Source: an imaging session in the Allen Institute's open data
# Two neurons, one ensemble: motor cortex earning water in bouts

In this session a mouse was asked to earn water with one neuron in its motor cortex. Fifteen minutes later, control was handed to a second neuron. That looks like two separate problems, but the circuit hardly treated them as such. Both neurons belonged to one ensemble, which switched on for a few seconds at a time and could then stay quiet for a minute and a half. Neither neuron detectably improved with practice.

The surprise is what came before the ensemble woke. The tone that opened each trial did almost nothing. While the first neuron was in control, a small advance of the water port was followed by a full bout of activity more than half the time. Because the neuron also moved the port, cause and effect are hard to separate, but brain and apparatus may have formed a loop in which a little progress brought more.

## The circuit and the task

Layer 2/3 of motor cortex is a network of interconnected excitatory neurons that combines sensory and other long-range input and passes it to the deeper output layers. Here 19 hand-picked cells, 150 micrometres deep in the primary motor cortex of a five-month-old male mouse, were imaged about 19 times a second for 27 minutes in all. They carried the slow calcium indicator GCaMP6s, which this mouse line expresses in excitatory neurons. Activity is given as the percentage by which a cell's fluorescence exceeded its resting level.

Each trial began with a motorised port returning to its starting position, and a tone. Whenever the chosen neuron's fluorescence passed a threshold, the port stepped towards the mouth, faster for brighter signals. Nine steps within ten seconds brought it into position, and a lick released water. The next trial then waited until the neuron had dropped below threshold. In published work on this task, mice typically raise the chosen cell's activity within tens of trials while most neighbours change little (Daie and colleagues, 2026, bioRxiv preprint).

This session had four runs. The first neuron, cell A, drove the port for two minutes under a lenient threshold and eleven minutes under a strict one. Cell B then took over, for 47 seconds under a lenient threshold and thirteen minutes under a strict one. The mouse earned 58 rewards in 153 trials. How much training it had had before is not known. The measurements below come from this one session; explanations are marked as interpretation or guess.

## Both chosen neurons belonged to one ensemble

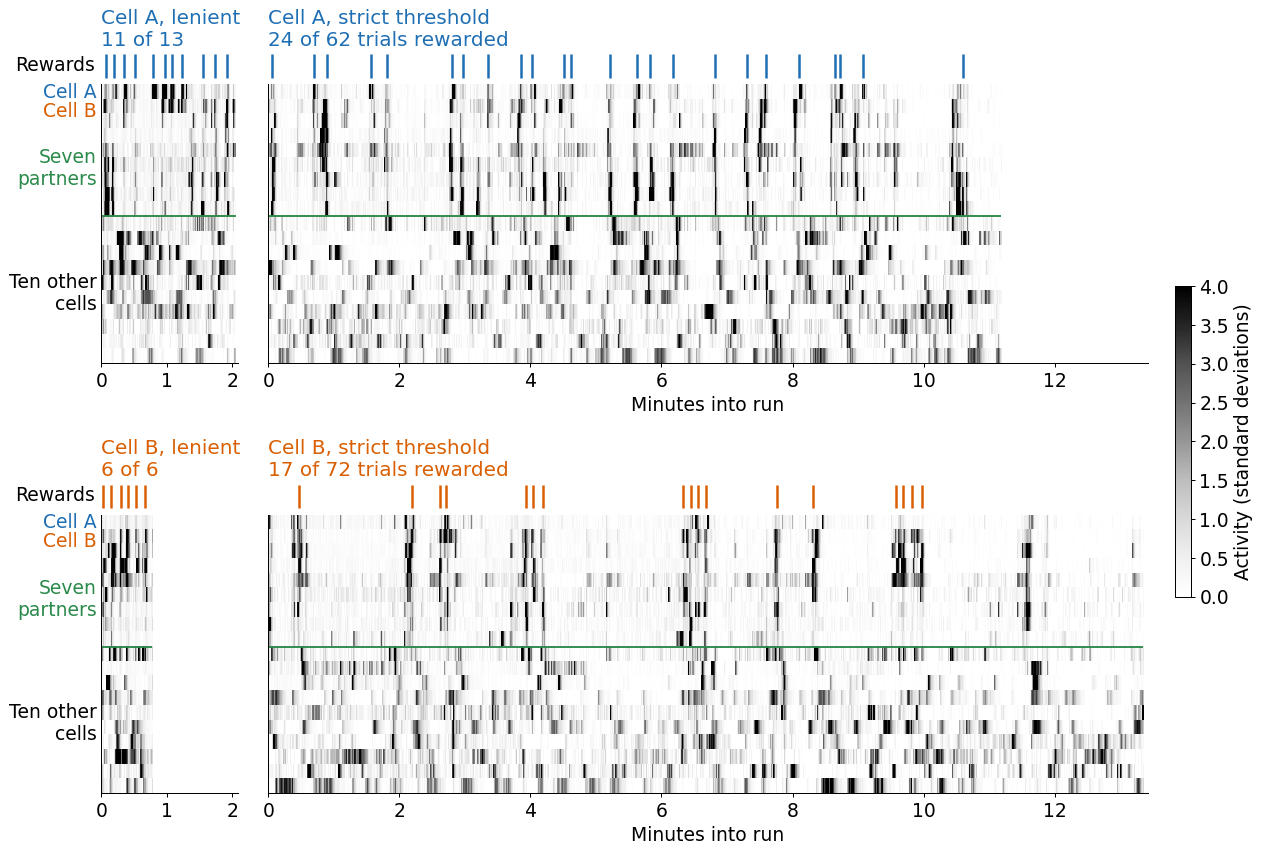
Nine of the 19 cells rose and fell together: A, B and seven partners, shown above the green line. Since the cells were hand-picked, that share need not hold for the cortex at large. The average correlation between two members was 0.42 in A's strict run and 0.39 in B's, whereas time-shifted traces gave at most 0.04. Eight of the nine most tightly coupled cells were the same before and after the handover. The other ten cells were active too, but had an average correlation near zero with the ensemble and with each other.

The ensemble worked in bouts, defined here from the seven partners alone so that the chosen cells do not enter the definition. The two strict runs held 51 bouts, typically four to five seconds long, which filled 21% of the time. Yet 39 of the 41 successful port arrivals fell inside one. The bout began a median of about 3.5 seconds before arrival, and before the first detected lick, although licks register only once the port is within reach. Members were just as coupled away from rewards (0.44 and 0.36), so drinking did not create the ensemble.

The signals include some light from surrounding tissue, but bouts were not a general brightening. Members rose to between about 70% and 300% above rest, while five of the other ten cells became reliably dimmer. No two members shared the frame-to-frame noise expected of one cell measured twice.

The brain did shift slightly in depth during bouts, however, and discounting measured motion lowered the correlations to 0.30 and 0.26. Similar shifts outside bouts left the cells near rest, so displacement alone does not produce the signal. The likeliest reading is that the ensemble fires with some bodily action, such as a postural adjustment or a preparation to lick, which also nudges the brain. Common input from that action would make either chosen cell a usable handle on the whole group.

## Bouts often followed a step of the port, and rarely the tone

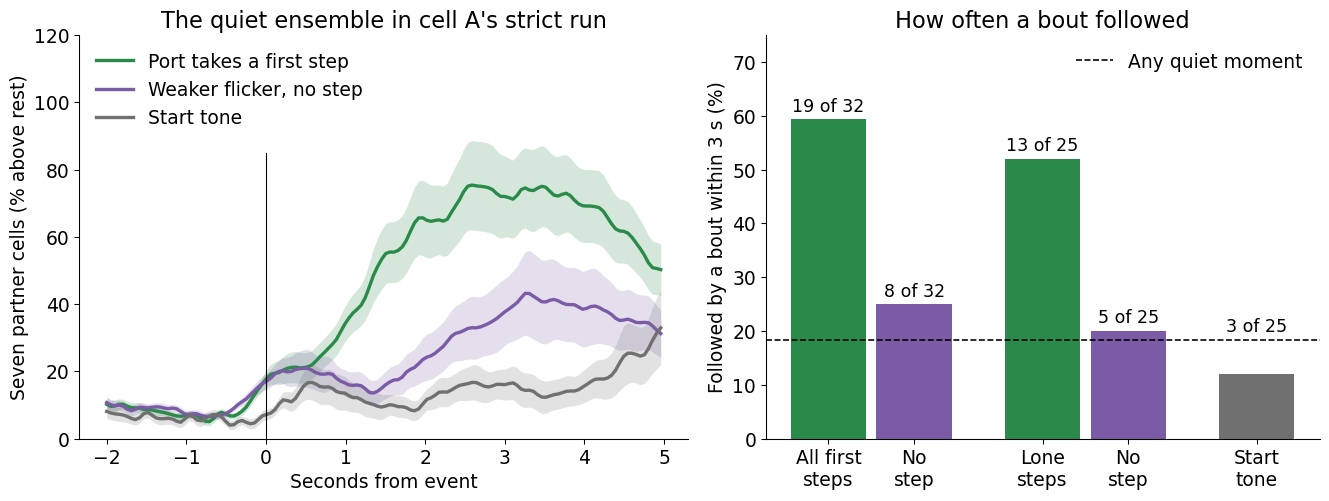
When a tone arrived while the ensemble was quiet, a bout followed within three seconds on 6 of 66 occasions across the two strict runs, or 9%. Arbitrary quiet moments did about as well, at 12%. The sound did seem to reach the circuit, lifting the partners by about 5% of resting fluorescence even when the port stayed still. But the response went no further. Sliding the chosen cells' activity to random times relative to the tones would have earned about as many rewards: 24 against 23 for A, and 16 against 19 for B, a difference within chance. This may partly reflect the choice of cells, since the published task deliberately conditions neurons that respond weakly to the tone.

The port was different. In A's strict run, shown in the figure, flickers in that cell sometimes moved the port while the ensemble was quiet. A bout followed 19 of these 32 first steps, or 59%, against 18% of all quiet moments in that run. The partners paused briefly and then climbed, reaching bout level a median of 1.2 seconds after the step. Twenty of that run's 30 bouts had a step in the two seconds before them. A step was not necessary, however: in B's strict run only 5 of 21 bouts had one.

The obvious rival is that the flicker was the start of a bout that would have come anyway. The most similar moments without a step in the same run led to a bout only 8 times in 32 (p = 0.01), but A's flicker in them was only half as large. Lone steps, with no second step for half a second, came from smaller flickers and still led to a bout 13 times in 25, against 5 in 25. The significance of that gap depends on how quiet is defined, and a comparison of A's threshold crossings with and without a step was not significant (16 of 28 against 6 of 19). The evidence is suggestive and falls short of proof.

The climb began about half a second after the step, which is late for a direct sensory response. It better fits an animal that notices the port move and then acts. In the published version of the task, a pole on the port gives the whiskers this information. My interpretation is that the advancing port served as one start signal for the ensemble. It was a better predictor of water than the tone, which came about every twelve seconds even when nothing followed.

## The chosen cells were quieter under the strict thresholds

Under the lenient thresholds, A earned 11 of 13 rewards and B earned 6 of 6. Under the strict ones they earned 24 of 62 and 17 of 72. A higher bar should cost some rewards, but even together with a slow dimming of the image it explains only about a third of this fall.

The recorded fluorescence predicts the outcome of 150 of the 153 trials, so one can ask what the same activity would have earned under the other rule. The lenient-run activity would have passed the strict rule on 10 of 13 and 5 of 6 trials, helped in A's case because that rule also reached top speed sooner. The strict-run activity would have passed the lenient rule on only 31 of 62 and 26 of 72, or about 35 and 33 without the dimming. The cells themselves had changed. Each chosen cell was 2.4 times as active in its lenient run as in the strict run that began about a minute later. Steady satiation fits poorly, since activity recovered when B's lenient run began.

The loop offers a possible mechanism. Under the lenient rules, the chosen cell sat above threshold for 50–60% of the ensemble's quiet time, so the port crept forward almost for free. Under the strict rules that share fell to 7% for A and 2% for B, whose threshold now lay about 150% above rest. The port never moved at all on 14 of A's 38 failed trials and on 46 of B's 55. B's strict run, with the fewest nudges, had 1.6 bouts a minute against 2.7 in A's strict run, and its longest silence was 92 seconds against 55. The difference in rate is uncertain (p = 0.07), and B's run also came later in the session.

The threshold need not have been the cause. The lenient runs were short, always came first, and may have been stopped precisely because they were going well. No two-minute stretch of A's strict run matched its lenient activity, but 6% of comparable stretches of B's did. The partners were 2.2 times as active in B's lenient run but only 1.1 times in A's, so frequent nudges did not always recruit more of the ensemble's activity.

## The handover changed which moments paid

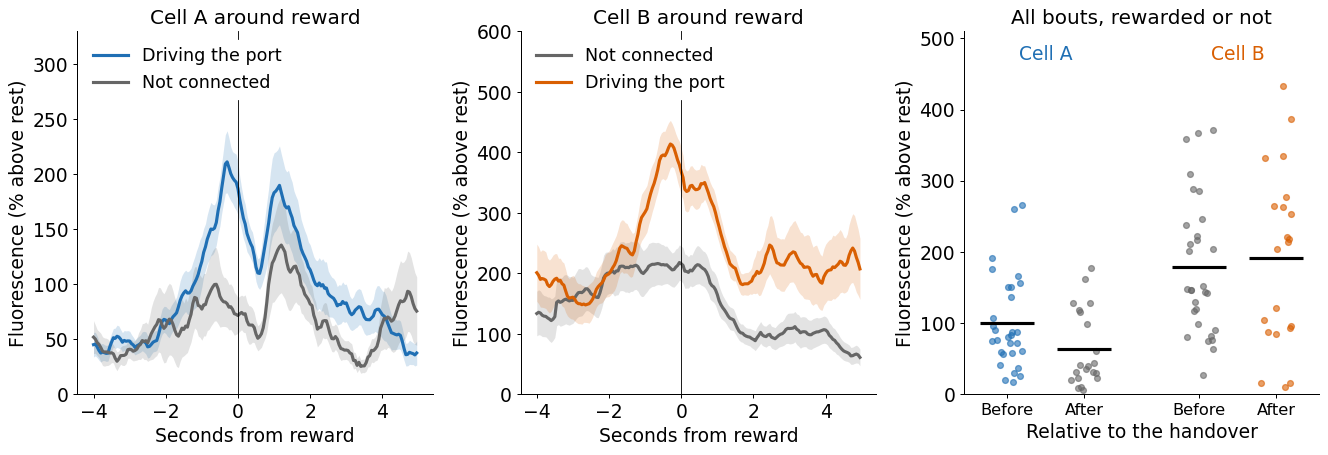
Averaged around rewards, the handover looks like rapid, cell-specific learning. In the last second before water, B rose from 212% above rest when it was a bystander to 372% when it drove the port. Cell A fell from 171% to 86%.

But the apparatus delivers water exactly when the chosen cell is bright, so it produces this pattern by selection. Across all bouts, rewarded or not, B averaged 179% before the handover and 192% after, no detectable change. Indeed, B's activity as a bystander would have met its own strict rule on 45% of trials, or 35% allowing for later dimming of the image. Once in charge, it met that rule on about a quarter. Cell A did weaken within bouts, from 99% to 63%, but the drop was unreliable among large bouts, and a partner that never drove the port lost as much or more.

Practice did not help either. Rewards in successive thirds of the strict runs numbered 9, 10 and 5 for A, and 7, 6 and 4 for B. Cell A's average activity stayed flat while it was in control, and B's slid from 66% to 45% above rest, within its ordinary swings. Resting fluorescence faded by about 14% between the two strict runs, and by 20% in B, but undoing that would have given B only one or two more rewards.

The usual result is improvement within tens of trials, but the published task sets the threshold at the cell's median spontaneous fluorescence, much like the lenient rules here. A plausible reason for the difference is that reinforcement needs attempts to work on. On most of B's trials the port stood still, and the circuit received no information about which of its cells mattered.

## Late in the session, success came in streaks

In B's strict run, a reward was followed by another on 9 of 17 occasions (53%). A failure was followed by a reward on only 8 of 54 (15%; p = 0.001 against shuffled trial order). The partners' activity in the second before the tone already ranked a coming success above a coming failure 86% of the time.

Much of this was one spell of activity paying more than once. The next tone came only about four seconds after the water, and about half of the repeat successes fell within the same long bout as the reward before. Lingering indicator signal is not the whole explanation, because in five of the nine B was below threshold at the tone and had to fire afresh.

Cell A's strict run showed no streaks: 29% success after a reward and 43% after a failure. Reward therefore had no fixed priming effect on the next trial. One interpretation is that the animal had begun to alternate between engaged spells spanning a few trials and long disengaged ones. Mice are known to switch between such states, in step with pupil size and body movement (Hulsey and colleagues, 2024, Cell Reports). Without those measures, arousal remains a good candidate here and an untested one.

## A sequence around the reward survived the handover

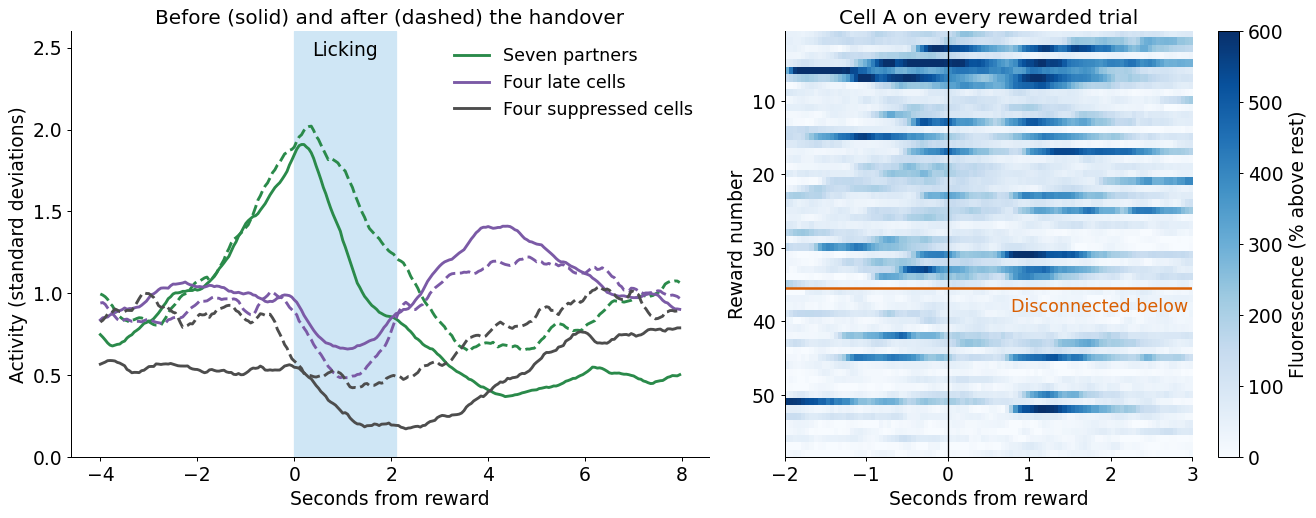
The mouse was ready when the port came. It licked before arrival on 43 of 58 rewarded trials, triggered the water a median of 0.1 seconds after arrival, and licked for about 2.1 seconds.

The cells divided this episode among themselves. The ensemble peaked around the delivery of water and declined while licking continued. Five cells outside it were suppressed during drinking, the most affected falling to a quarter of its average activity. The brain also shifted then, but four of the five dips largely remained once that motion was discounted. Four cells, including one of those five, rose as licking ended and were most active as a group four to five seconds after the reward. The figure shows that overlapping cell with the late group. Most cells kept much the same time course whichever neuron drove the port, with a median correlation of 0.73 across the handover.

The sequence could be read out without either chosen cell. A readout trained on one side of the handover and tested on the other distinguished approach, drinking, the aftermath and idle waiting. It was 36% correct with one cell, 45% with three, 56% with eight and 65% with all 17, where chance is 25%. Telling approach from waiting was much easier: a single partner ranked the two correctly 91% of the time, and three partners 95%. The ensemble carries one message redundantly, and the finer phases need cells from outside it.

The late cells are not clearly reward detectors. Their rise after rewarded bouts could not be distinguished from that after the 18 unrewarded ones, and their peak overlaps the next tone and the port's withdrawal. They may mark the end of an action, perhaps released from inhibition recruited during it. Activity tied to the end of drinking has also been reported in this task by Daie and colleagues.

## Cell A had a second, sharply timed burst

Cell A did something that no other cell did as often. Its signal fell as drinking began, and then on 17 of the 58 rewards it burst again, as the right-hand panel above shows. Equally long intervals picked at random from bouts would have held about seven such rises. The burst added an average of 220% of resting fluorescence. It rose most steeply 0.8 seconds after the water, and half of the bursts fell between 0.76 and 0.90 seconds, a spread of about three imaging frames.

This burst could earn nothing, since the trial was already won. It occurred after 13 of 35 rewards while A was connected and 4 of 23 after it was disconnected, at nearly the same delay. It came mostly when the cell had just been busy, following 14 of the 29 rewards before which A was most active and only 3 of the other 29 (p = 0.003). Its size, though, did not scale with that earlier activity.

Neurons in mouse primary motor cortex are known to respond to reward (Lee and colleagues, 2022, eLife). The fixed delay and all-or-none occurrence here suggest a discrete event in drinking. My guess is an adjustment of the jaw or posture, perhaps resuming a movement that the first licks interrupted. Either way, the neuron chosen as a control signal also had precisely timed activity of its own, which continued after it lost the port.

## What this circuit appears to do

These cells appear to follow the stages of an action: one group is active as the mouse works towards water, others are suppressed while it drinks, and others fire when it stops. The interface tapped the first group at two points and did not measurably reshape it. Success came almost only when that group switched on. It could do so unprompted, but the port's own advance may have helped to start it. That idea makes a direct prediction: a free step of the port, given at random during a silence, should often start a bout about a second later, while an extra tone should not.

